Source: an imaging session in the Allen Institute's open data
# Visual cortex cells that go quiet when a grating comes on

A high-contrast grating drifting across the screen is the standard way to make visual cortex fire. Among the sparsely labelled upper-layer cells of this mouse's primary visual cortex, it mostly did the opposite. Of 153 active excitatory cells, 91 were suppressed by gratings and 24 were driven. Together the cells were half as active during a grating as in the blank gap that followed.

The suppression had a geography. In some cells a small patch of grating was enough to shut activity off, provided it fell near the place that excited their neighbours. These cells had receptive fields shaped like holes, wider than the excitatory fields around them. The picture that emerges is of cells with activity of their own, which a strong stimulus clears away locally while a few selective cells fire.

## The circuit and the experiment

Layer 2/3 of primary visual cortex (V1) receives visual signals from layer 4 and passes them on to other cortical areas. Its excitatory pyramidal cells connect to each other and to local inhibitory cells. Other work has shown that one inhibitory class, the somatostatin cells, pools the output of pyramidal cells over a wide area and suppresses them when a stimulus is large (Adesnik et al., 2012, Nature). A second class, the VIP cells, inhibits the somatostatin cells. High-contrast gratings excite somatostatin cells and suppress many VIP cells (Millman et al., 2020, eLife).

Suppression below baseline is not the expected behaviour of pyramidal cells, however. Millman and colleagues found it rare outside the VIP class, including in the Cux2 line used here. They note that classical studies put such "suppressed-by-contrast" neurons at 1–5% of visual cells.

This session comes from one 107-day-old male mouse in the Allen Institute's OpenScope programme. A scattered minority of its upper-layer excitatory cells, marked by the gene Cux2, carried the calcium indicator GCaMP6f. A two-photon microscope imaged four sites in V1 for 68 minutes, about 9.5 times a second. Each site was imaged at 130 µm below the surface and at a second depth of 232 or 270 µm. Of 279 candidate cells, 153 were cell-sized, away from the image edge and clearly active. "Activity" below means firing inferred from their calcium signals.

The mouse had no task and was free to run on a disc. For ten minutes it saw small grating patches back to back, a quarter of a second each, at 81 positions. After a ten-second blank came 1,500 large gratings at 80% contrast, each lasting 1 s and followed by a 1.25 s gap. They combined four orientations, five stripe widths and five drift rates. The recording ended with a minute in which no stimulus was logged. All measurements below are from this session; the mechanisms offered are interpretations.

## 1. Gratings suppress most of the active cells

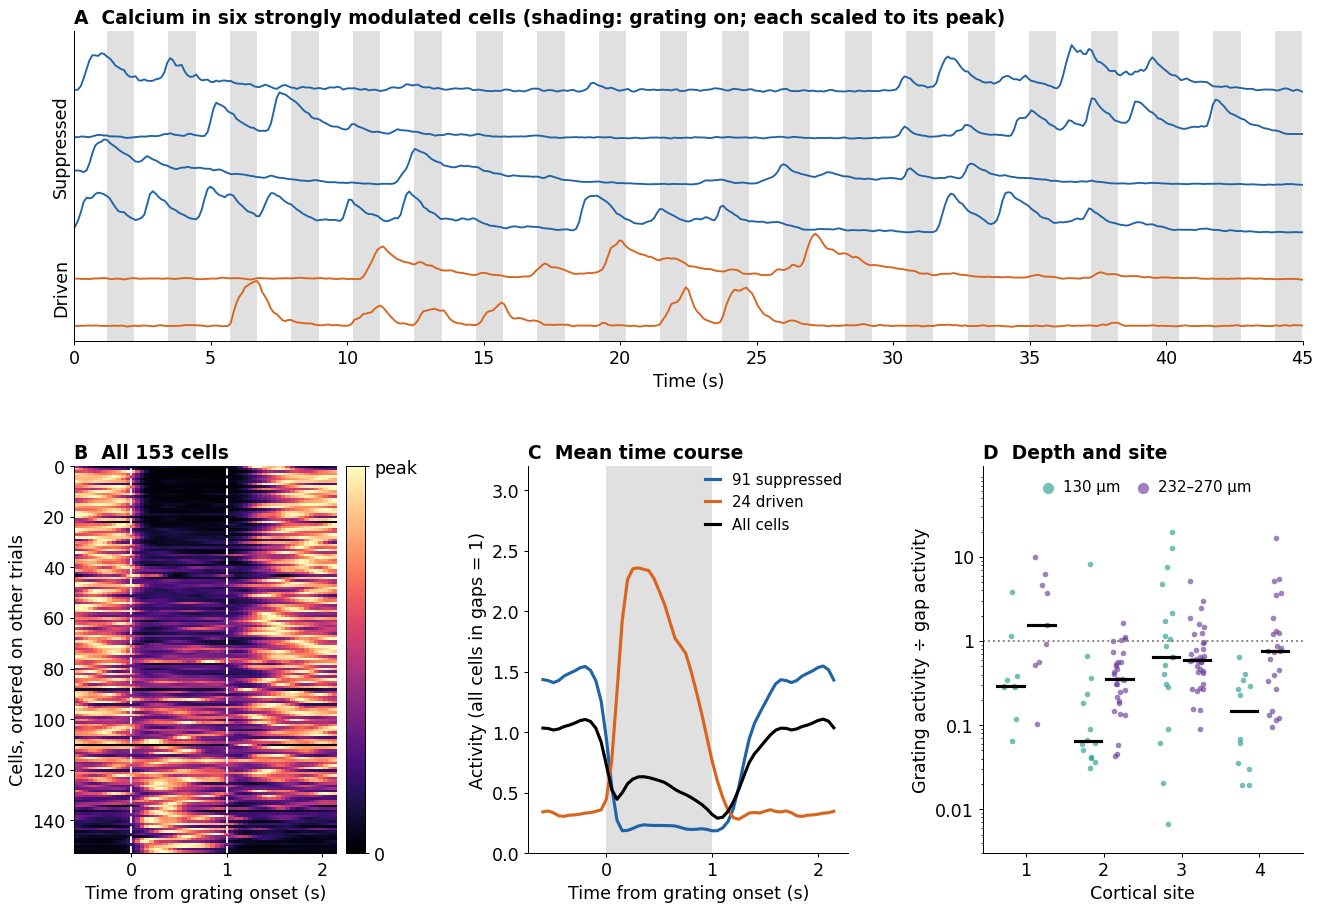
Calcium in a suppressed cell climbs during the gaps and decays when the next grating appears (panel A). Across all cells, activity during gratings was 52% of activity in the gaps. The 91 suppressed cells, 59% of the sample, together fell to 16% of their gap level. The typical one fell to 27%, and 25 cells fell below a tenth.

The switch closed faster than it opened (panels B and C, where inferred activity runs about 0.1 s early). Suppression was complete within about 0.15 s of grating onset and held for the full second. Activity came halfway back about 0.3 s after the grating ended. Each cell kept its character, so that its balance of grating and gap activity in the first half of the grating series predicted that in the second (correlation 0.91).

A clock error of about a second could fake this result by swapping gratings and gaps. But the cells began to carry information about each grating within a few tenths of a second of its logged onset, early and late in the session alike. Nor does the result come from subtracting background light. Uncorrected fluorescence fell in 84 of the 91 cells, typically by three times as much as in the surrounding tissue. The population ratio was 51% with the mouse standing still, and 53% with all 279 candidates included. Its size does depend on the busiest cells: without the ten most active in the gaps, it was 76%.

The likely mechanism is that a strong stimulus recruits inhibition broadly and excitation narrowly, so most cells receive a net loss. Withdrawal of a steady excitatory input would look the same in calcium, and this recording cannot separate the two.

## 2. Shallow cells tend to be more suppressed, and a selective minority carries the stimulus

At 130 µm, 42 of 55 cells (76%) were suppressed, against 49 of 98 (50%) in the deeper planes. The median shallow cell kept 29% of its gap activity during gratings, and the median deep cell kept 56%. This difference appeared at three of the four sites (panel D). At the remaining site the two depths were alike, so position across the cortex may matter too. The deeper cells may escape more often because they receive stronger drive from layer 4.

The quietened population still reported what was on the screen. The 24 driven cells produced 54% of all activity during gratings. More cells responded if given exactly the right stimulus: 53 had a best grating that, on separate trials, lifted them above their gap level. Ten of these were cells that gratings suppressed on average. For 38 of the 53, the best grating drifted at the slowest rate tested, 1 Hz. One second of population activity identified the orientation on 75% of trials, where chance is 25%, and the exact grating on 28%, where chance is 1%.

Faster drift tipped the balance further towards silence. Population activity was 80% of the average gap level at 1 Hz and 33% at 15 Hz. About four-fifths of that drop came from weaker responses in the non-suppressed cells. The suppressed cells stayed near silence at 15 Hz, so their source of suppression plausibly follows a wider range of speeds than the excitation does.

## 3. Some receptive fields are holes

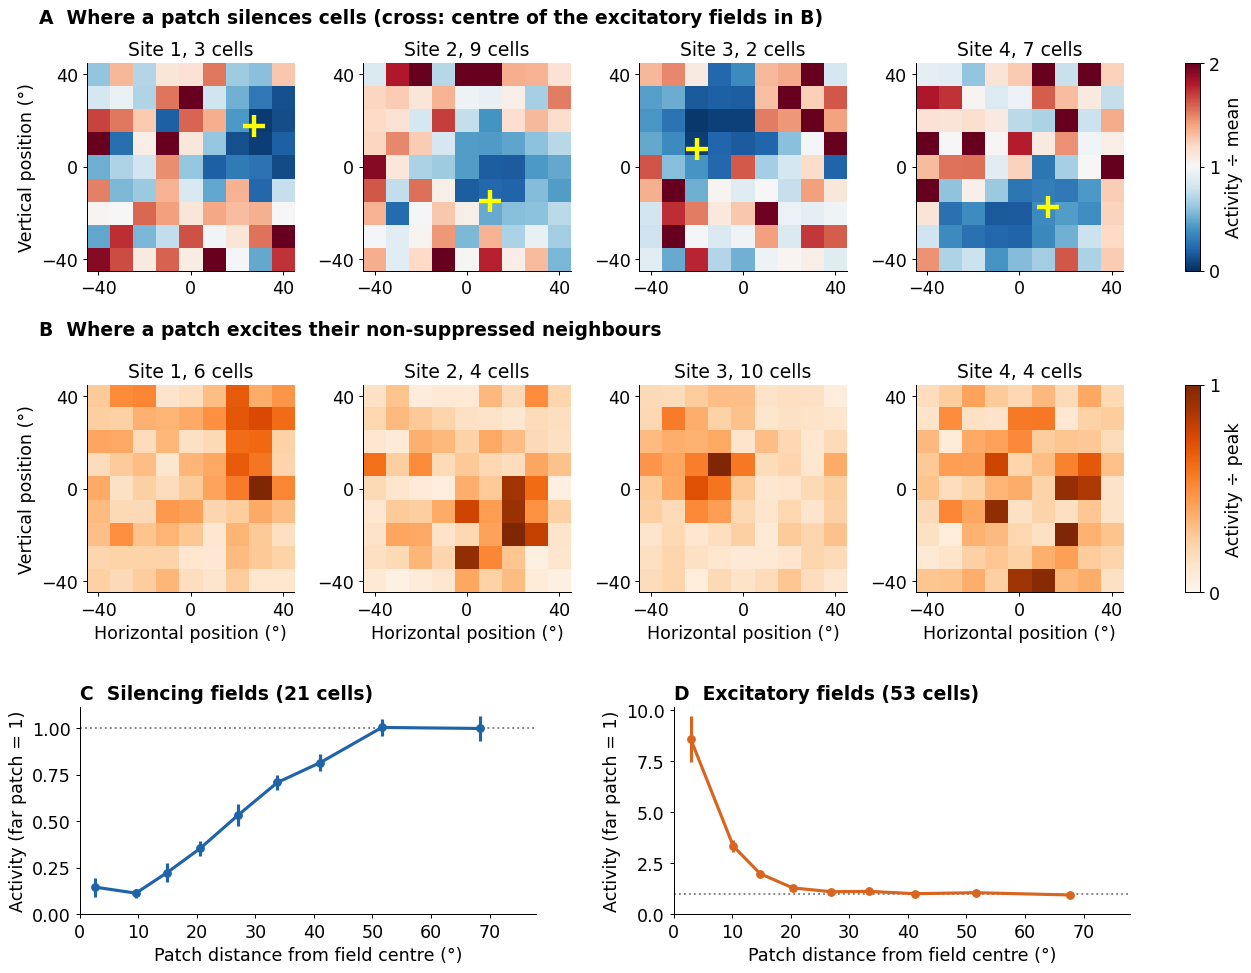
The small patches revealed mainly excitatory receptive fields in 53 cells. Over half of these were suppressed by the large gratings, as strong surround suppression would predict. In another 21 cells, the dominant feature was a region where a patch turned the cell off (panel A). Nineteen of these 21 were also suppressed by the large gratings, and 14 lay at the shallow depth.

The holes were deep and wide. On trials not used to locate it, a patch within about 10° of a hole's centre cut activity to 11–15% of the level seen with a distant patch. The effect fell to half strength about 28° from the centre (panel C). Excitatory fields raised activity nearly ninefold at their centre and fell to half strength within about 8° (panel D). That comparison flatters the holes, since activity cannot drop below zero. Counting a halving and a doubling as equal changes gives about 22° against 13°.

The holes followed the cortical map of visual space. Each site's hole lay over roughly the region that excited its non-suppressed cells (panels A and B). A hole's centre was a median of 16° from its own site's excitatory centre and 38° from those of the other sites. In 64 of the 91 suppressed cells, patches near the site's centre gave less activity than distant ones, and the median cell's activity was halved. Leaving out the clear holes, it still fell to about 60%.

This argues against a brain-wide cause such as startle or a change in alertness, since one patch could silence cells at one site and spare those at another. It also goes beyond the usual account of surround suppression, in which a small central stimulus excites a cell and a large one does so less. For the cells with holes, the small central stimulus was already suppressive. Inhibitory cells that pool over the neighbourhood, as somatostatin cells do, would produce a hole of this kind in any active cell that the patch fails to excite. The patches had only one stripe width and speed, so another small stimulus might have excited these cells.

## 4. Gratings that silence equally leave different aftermaths

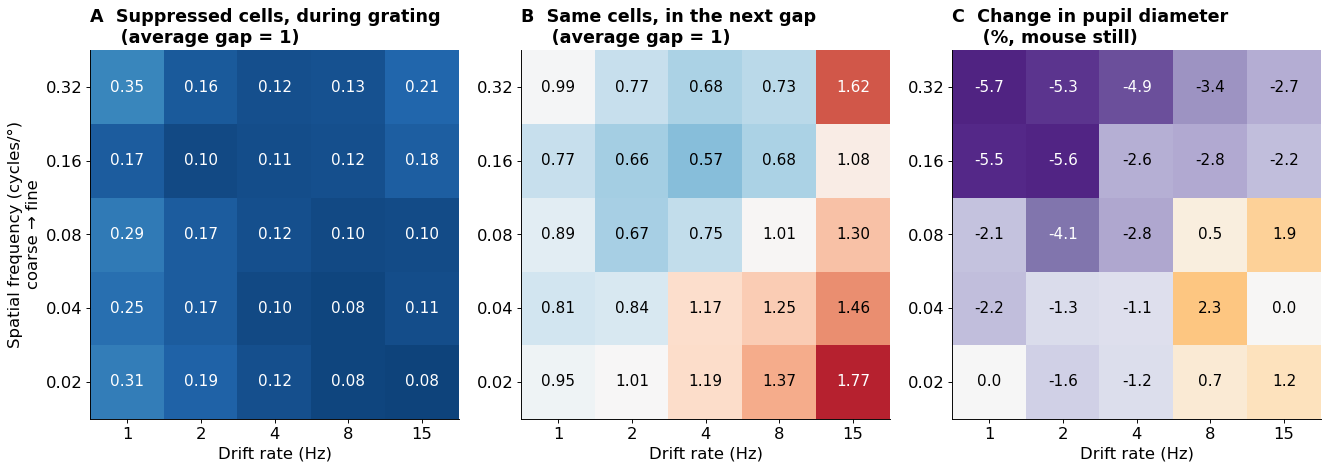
All 25 combinations of stripe width and drift rate suppressed the 91 cells, to between 8% and 35% of their average gap level (panel A). What happened next varied threefold (panel B). After coarse, fast gratings the cells returned at 1.47 times their average gap level. After medium-fine gratings drifting at 2–4 Hz they reached only 0.66. Yet the two kinds had silenced them almost equally, to 9% and 12%, although near-silent cells could hide unequal inhibition.

The difference ran the same way in 69 of the 91 cells and was still 2.2-fold about a second after the grating ended. The full pattern repeated between the two halves of the series (correlation 0.87). At every stripe width the return was strongest after 15 Hz drift, reaching 1.62 even for the finest stripes. Gap activity thus carries a trace of the preceding stimulus. One guess is that some gratings leave behind slow inhibition or tired input synapses, while fast flicker releases the cells cleanly or adds a rebound.

The pupil also distinguished the gratings (panel C). In the still mouse its diameter shrank by 4.4% for the finest stripes and by only 0.3% for the coarsest. Constriction cannot explain the silencing, because coarse, fast gratings suppressed the cells deeply with no constriction at all. It remains a rival explanation for the aftermath, since gratings that narrowed the pupil tended to be followed by weaker gaps (correlation 0.64 across the 25 kinds). Among repeats of the same kind of grating, though, pupil change and gap activity were almost unrelated. The constriction could be a reflex to pattern or a response to small brightness errors in the display.

## 5. Activity continues when the stimuli stop

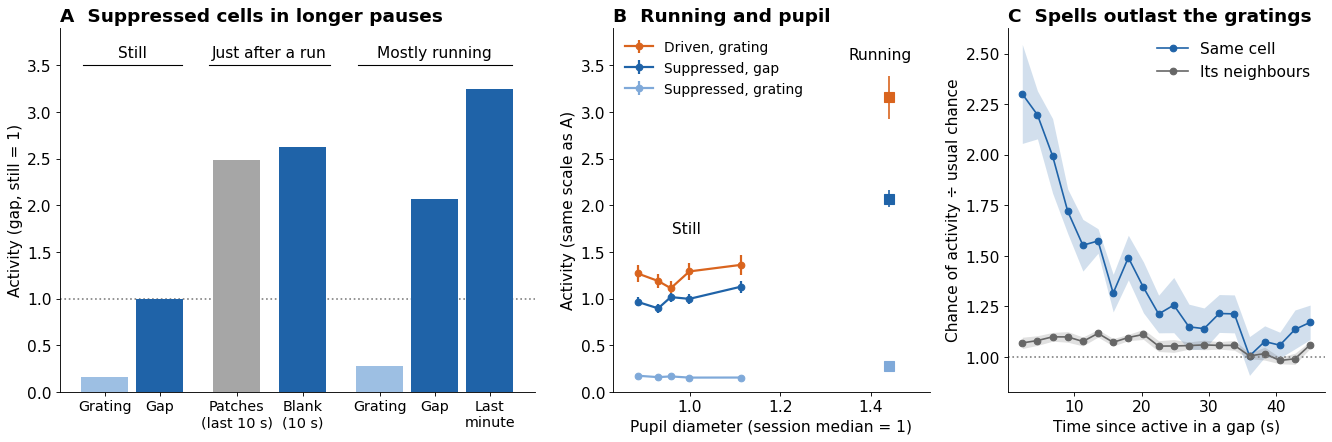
If gap activity were only a brief response to the grating's disappearance, it should die away in a longer pause. It did not (panel A). In the final minute, when the mouse mostly ran, the suppressed cells together reached 3.3 times their still-mouse gap level, against 2.0 in gaps during running. They remained at 3.1 in the last 20 s, when the mouse had largely stopped but its pupil was still a third wider than at rest.

In the ten-second blank, with the mouse still, they were at 2.6 times the gap level. The blank need not have caused this, because they were already at 2.5 during the last patches, after a short run. Five cells supplied about 40% of the total, and only 40 of the 91 exceeded their own gap level. A cell's activity in this blank predicted its activity in the gaps (rank correlation 0.48) and said nothing about its activity during gratings (0.02).

These cells can therefore stay active well beyond a brief rebound, and the short gaps may show them only partly recovered. Their true resting level is unknown, however. Both long pauses followed prolonged stimulation and came during or soon after running, and the screen's appearance in the last minute was not recorded.

## 6. Running doubles the activity without lifting the suppression

The mouse ran on 190 grating trials, typically at only 4 cm/s, and stood still on 1,237. Running multiplied the driven cells' grating responses by 2.4 and the suppressed cells' pooled gap activity by 2.0 (panel B), or 1.6 in the median suppressed cell. Both pooled gains exceeded anything obtained by shifting the running record in time. Gratings nevertheless cut the suppressed cells to 14% of their gap level during running, much like the 16% at rest.

Other work has shown that locomotion weakens surround suppression in V1 (Ayaz et al., 2013, Current Biology), so a release might have been expected. Here running seems to scale the cells' drive while the grating removes a fixed share of it.

Not every cell followed the average. Running raised gap activity in 36 suppressed cells and lowered it in 21. The increase was the more general property: 35 of the 36 were also more active when the mouse ran during the patches, whereas only 7 of the 21 were again less active.

Pupil size at rest mattered less. Between the narrowest and widest fifths of still trials, diameter differed by 26% and gap activity by about 17%. Running widened the pupil by 45% and came with most of the eye movements; 93% of 188 rapid gaze shifts fell within a second of wheel movement. The gain thus belongs to an active state in which locomotion, high arousal and eye movements cannot be separated. Neuromodulators such as acetylcholine are a likely source.

## 7. Cells have their own active spells, which outlast the interruptions

A suppressed cell did not fire in every gap. The typical one produced a clear calcium rise in only 3% of them, and those occasions came in runs. Among some 60 cells active often enough to judge, a cell that fired in one gap was 2.3 times as likely as usual to fire in the next, although a grating had intervened (panel C). The excess was about twofold after three gratings and had mostly faded by 20–25 s. Its neighbours' chances rose only about 1.1-fold.

These spells occurred in the still mouse, and most of the persistence remained after allowing for the stimulus, pupil and gaze. It also remained when calcium had returned to baseline between bursts. Gaze direction by itself predicted almost none of the typical cell's gap activity, which argues against cells simply seeing a fixed edge of the screen.

The suppressed cells were switched off together, but they did not fire as one group. Their gap-to-gap fluctuations correlated at 0.05 within a site and 0.02 between sites. The strongest shared pattern held 5.5% of their variance, against 1.8% by chance. The weak partnerships were fairly stable, since pairs that fluctuated together in the gaps tended to do so during the patches (correlation 0.40). Among grating-responsive neighbours, similar tuning barely predicted shared gap activity (0.11).

A grating therefore seems to block a cell's output without erasing whatever made it ready to fire. That readiness might reside in slow membrane currents or in a persistent input from elsewhere.

## How far this reaches

The figure of 59% describes the labelled cells of one mouse. The label itself was sparse: each 400 µm field showed only scattered glowing cell bodies, and although nearly all the bright ones were active, they yielded just 9 to 35 cells per plane. These may be an unrepresentative subset of layer 2/3, and their excitatory identity rests on the genetic label. The contrast with Millman and colleagues is also inexact, since their gratings drifted at 1 Hz, where suppression here was weakest. This line occasionally shows epilepsy-like events (one of seven mice in Steinmetz et al., 2017, eNeuro), but no population-wide discharges were seen here; apart from one brief imaging artefact, no more than about an eighth of the cells rose sharply at once.

Whether this mouse is unusual, or whether such cells are commonly passed over as unresponsive, needs other animals to settle. The local-inhibition account makes a clear prediction. Somatostatin cells at each site should fire to patches across the same region, some 55° wide, in which their excitatory neighbours fall silent, and inactivating them should fill in the holes.

